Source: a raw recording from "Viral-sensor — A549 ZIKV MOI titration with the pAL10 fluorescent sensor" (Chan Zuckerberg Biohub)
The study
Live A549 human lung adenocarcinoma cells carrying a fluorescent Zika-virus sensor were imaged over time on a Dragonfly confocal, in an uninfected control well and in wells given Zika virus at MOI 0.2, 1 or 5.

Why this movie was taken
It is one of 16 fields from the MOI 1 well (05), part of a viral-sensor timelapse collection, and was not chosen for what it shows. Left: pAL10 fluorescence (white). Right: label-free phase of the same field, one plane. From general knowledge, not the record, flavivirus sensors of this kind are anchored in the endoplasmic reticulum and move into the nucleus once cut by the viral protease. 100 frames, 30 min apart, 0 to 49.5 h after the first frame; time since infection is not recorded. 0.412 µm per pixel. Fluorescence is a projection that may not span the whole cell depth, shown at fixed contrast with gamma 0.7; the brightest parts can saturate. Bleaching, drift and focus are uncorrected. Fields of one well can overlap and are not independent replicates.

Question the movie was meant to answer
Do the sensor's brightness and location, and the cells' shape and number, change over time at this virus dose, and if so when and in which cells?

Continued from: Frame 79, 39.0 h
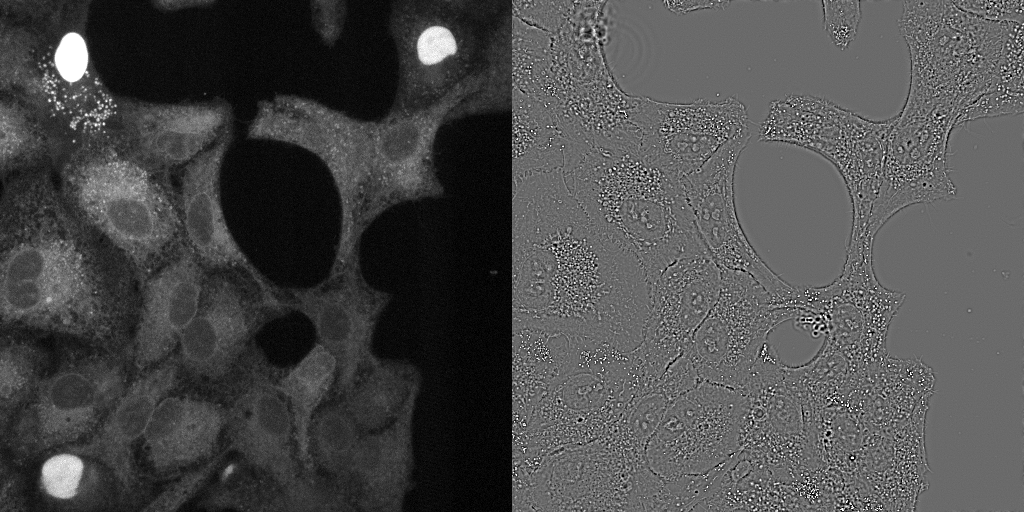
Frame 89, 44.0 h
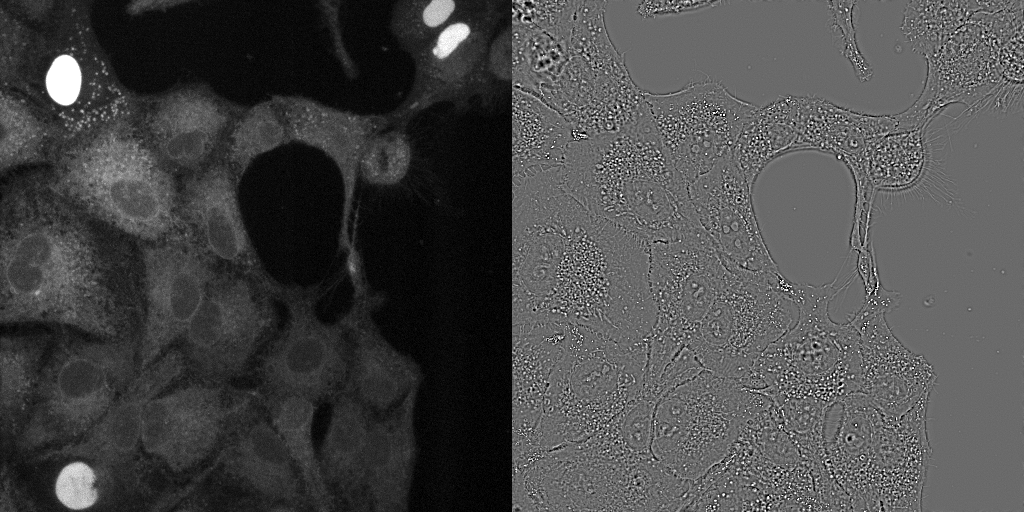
The upper group's pAL10-positive cell divides, showing how mobile its nuclear sensor is. At 40.5 h its nucleus dims while its cytoplasm brightens; by 41.5 h the cell is round and almost evenly filled, and by 42.5 h two daughters with bright nuclei have spread. By 44.0 h these nuclei are brighter still beside dim cytoplasm. This fits soluble sensor, freed from the ER, escaping as the nuclear envelope opens and being reimported afterwards. Thus a positive nucleus can be inherited without new cleavage, and whatever caused it does not block mitosis; infection is still unproven.

A neighbour offers a contrast: flat at 43.0 h, by 44.0 h it rounds on retraction fibres with pAL10 around a dark bar, probably a metaphase plate excluding ER-bound, uncut sensor.

The advancing lamella meets the island by 40.0 h. The hole beside the bridge-crossing cell widens until 41.0 h, then shrinks as that cell moves away and its neighbours spread, and is nearly closed by 44.0 h. The lower positive nucleus is notched again, but its cell stays flat.

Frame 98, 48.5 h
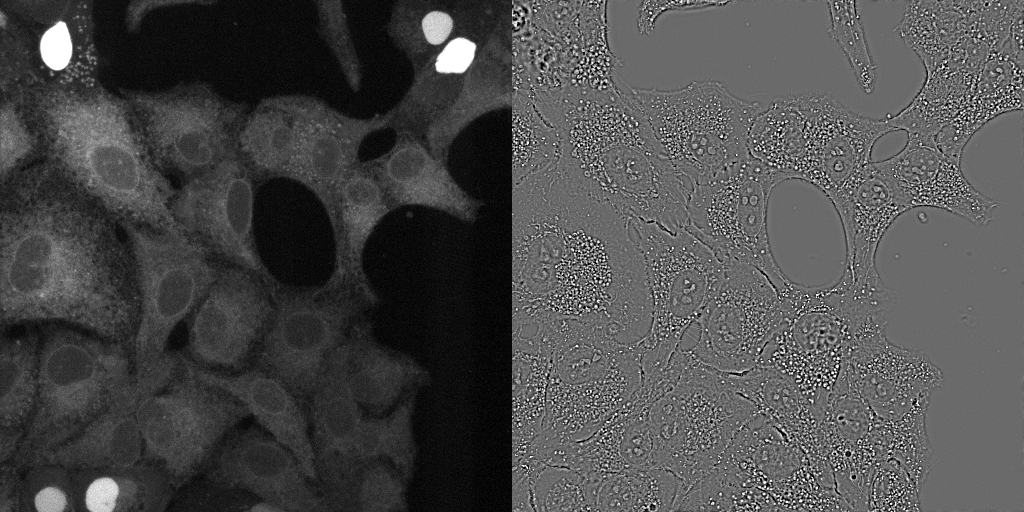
A second pAL10-positive lineage doubles by division, repeating the upper group's pattern. The lower cell's nucleus is still intense at 45.5 h, but by 46.0 h its sensor has spilled through a broad cell in which only a faint nuclear outline remains; it is even by 46.5 h, and two compact daughters appear at 47.0 h. From 47.5 h pAL10 gathers in two small nuclei beside dimming cytoplasm, and these brighten further by 48.5 h. This again fits soluble sensor released at nuclear-envelope breakdown and reimported, so the five positive nuclei now in view overstate the number of cells that originally switched.

Two uncut cells provide the internal contrast. Daughters of the neighbour in metaphase at 44.0 h separate by 45.0 h and flatten with dark, rimmed nuclei by 47.0 h, and a dim edge cell rounds at 46.5 h around a dark, ER-free bar and leaves two cells by 47.0 h. Division therefore redistributes cut-like sensor but does not create it. The ER-packed cells also keep dark nuclei.

The spreading daughters and their neighbours shrink the sheet's large opening, although a small one opens beside the upper group. With no visible death, infection of the positive cells remains unproven.

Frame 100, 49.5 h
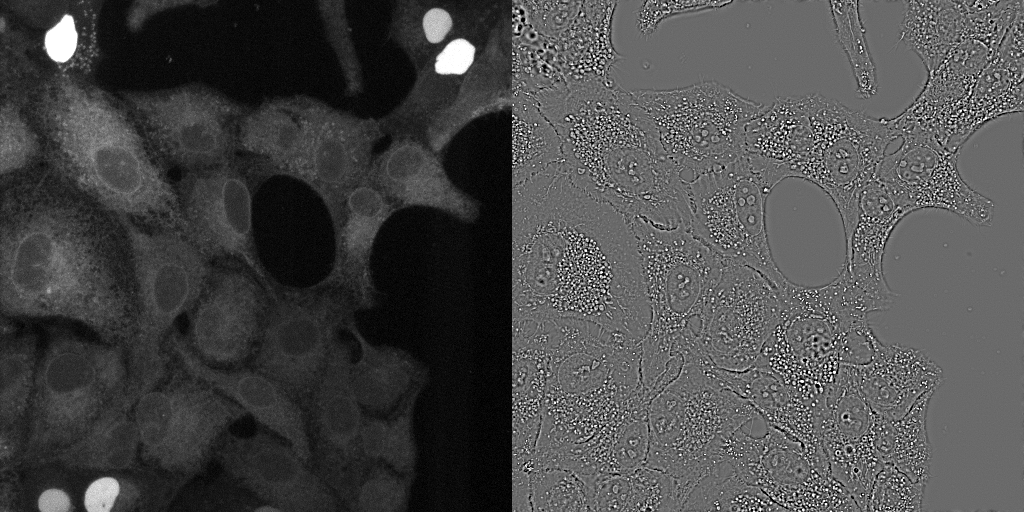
The sheet ends the recording in the same mixed state, with no new cell releasing pAL10 into its nucleus. All five positive nuclei stay bright in flat cells. The lower pair, born around 47 h, keeps its sensor concentrated, while touching neighbours remain dark and rimmed. In the large cell beside the upper ER-packed one, a short pAL10 line persists across the nucleus. It is probably a nuclear-envelope fold carrying ER-bound sensor, not imported product, which would fill the nucleus.

Cell contacts are still turning over: neighbours narrow the small opening beside the upper group to a slit, while a new gap bridged by a thin strand appears near the free edge. This fits ordinary crawling and pulling rather than viral damage.

Over 49.5 h, then, only a few lineages carry cut-like sensor, and those followed survive and can divide. All entered view with sensor already nuclear, so this field cannot date the switch. Comparison makes infection the likelier cause: two uninfected fields show no such nuclei over the same period, and in another field of this well nuclei fill within a few hours while their cytoplasm dims. Without viral staining this stays an inference.

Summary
In these A549 cells, pAL10 reports viral protease activity by location: uncut sensor stays in the ER and around a dark nucleus, while cut sensor should fill the nucleus. For the first 24 h every visible cell kept the uncut pattern while the island crawled, tore and resealed. Cells divided repeatedly (about 1, 11, 12.5, 13.5, 20 and 21.5 h); the large tear at 12.5 h came from two neighbours losing their nuclear envelopes and rounding together. Rounding packed the ER and brightened it without any nuclear import. From 24.5 h, cells with intensely bright nuclei entered the field, with three intense ones and a moderate fourth in view by 30.5 h. The fourth more than doubled in brightness between 28.0 and 36.0 h, then left. Nuclei were notched at times, but the cells stayed flat. Two lineages divided, around 41.5 and 47 h. Their sensor spread through the mitotic cell and re-concentrated in the daughter nuclei, giving five bright nuclei by 48.5 h. Cells touching them stayed dark and rimmed, migration merged the groups into one sheet with gaps, and no death was evident by 49.5 h.

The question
The movie answers this partly. Sensor location differs sharply between cells: no bright nuclei at 0 or 17.0 h, one at 27.5 h, three intense and one moderate at 35.0 h and five at 49.5 h. Most of this rise comes from entry into view and division. One nucleus gained sensor while watched, but it was already filled when it appeared, so onset here is unknown. Other fields give the context. Two uninfected fields show no filled nuclei over 49.5 h; in another field of this MOI 1 well nuclei fill between about 12 and 17 h after the first frame; and an MOI 5 field goes from almost none before 14 h to more than a dozen by 24.5 h. Viral cleavage is therefore the likelier cause, in few cells of this field. Dimming of most cells also occurs in the uninfected fields, so it is not a viral effect. Cell number rises through division and immigration. Shape changes mostly accompany division and crawling, with no clear virus-induced rounding or loss.

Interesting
First, cut-like sensor passes through mitosis and returns to both daughter nuclei (40.5–44.0 h, 45.5–48.5 h), so counting bright nuclei overstates switching events. I am confident of this redistribution and, given the uninfected fields, fairly confident of its viral origin. Lineage tracking with viral-protein or RNA staining, plus an uncleavable sensor, would test it.

Second, some cells keep ER packed beside cleft or notched nuclei for many hours without detectable import. They arose directly from the 12–13 h mitoses, one with a lobed nucleus from 13.5 h, and an uninfected cell also leaves ER-packed daughters after dividing. The aftermath of division therefore leads, ahead of early replication membranes or ER stress. Double-stranded RNA, ER-stress and DNA-content staining in the same cells would separate them.

Third, positive cells carry bright cytoplasmic puncta: in one they clustered at 35.0 h and dispersed by 39.0 h, and nuclei filling in the neighbouring field are accompanied by similar puncta. They may be lysosomes or autophagosomes clearing sensor, but dimmer puncta also occur in uninfected cells, so this is tentative. LysoTracker or LC3 imaging, with lysosomal inhibition, would test it.

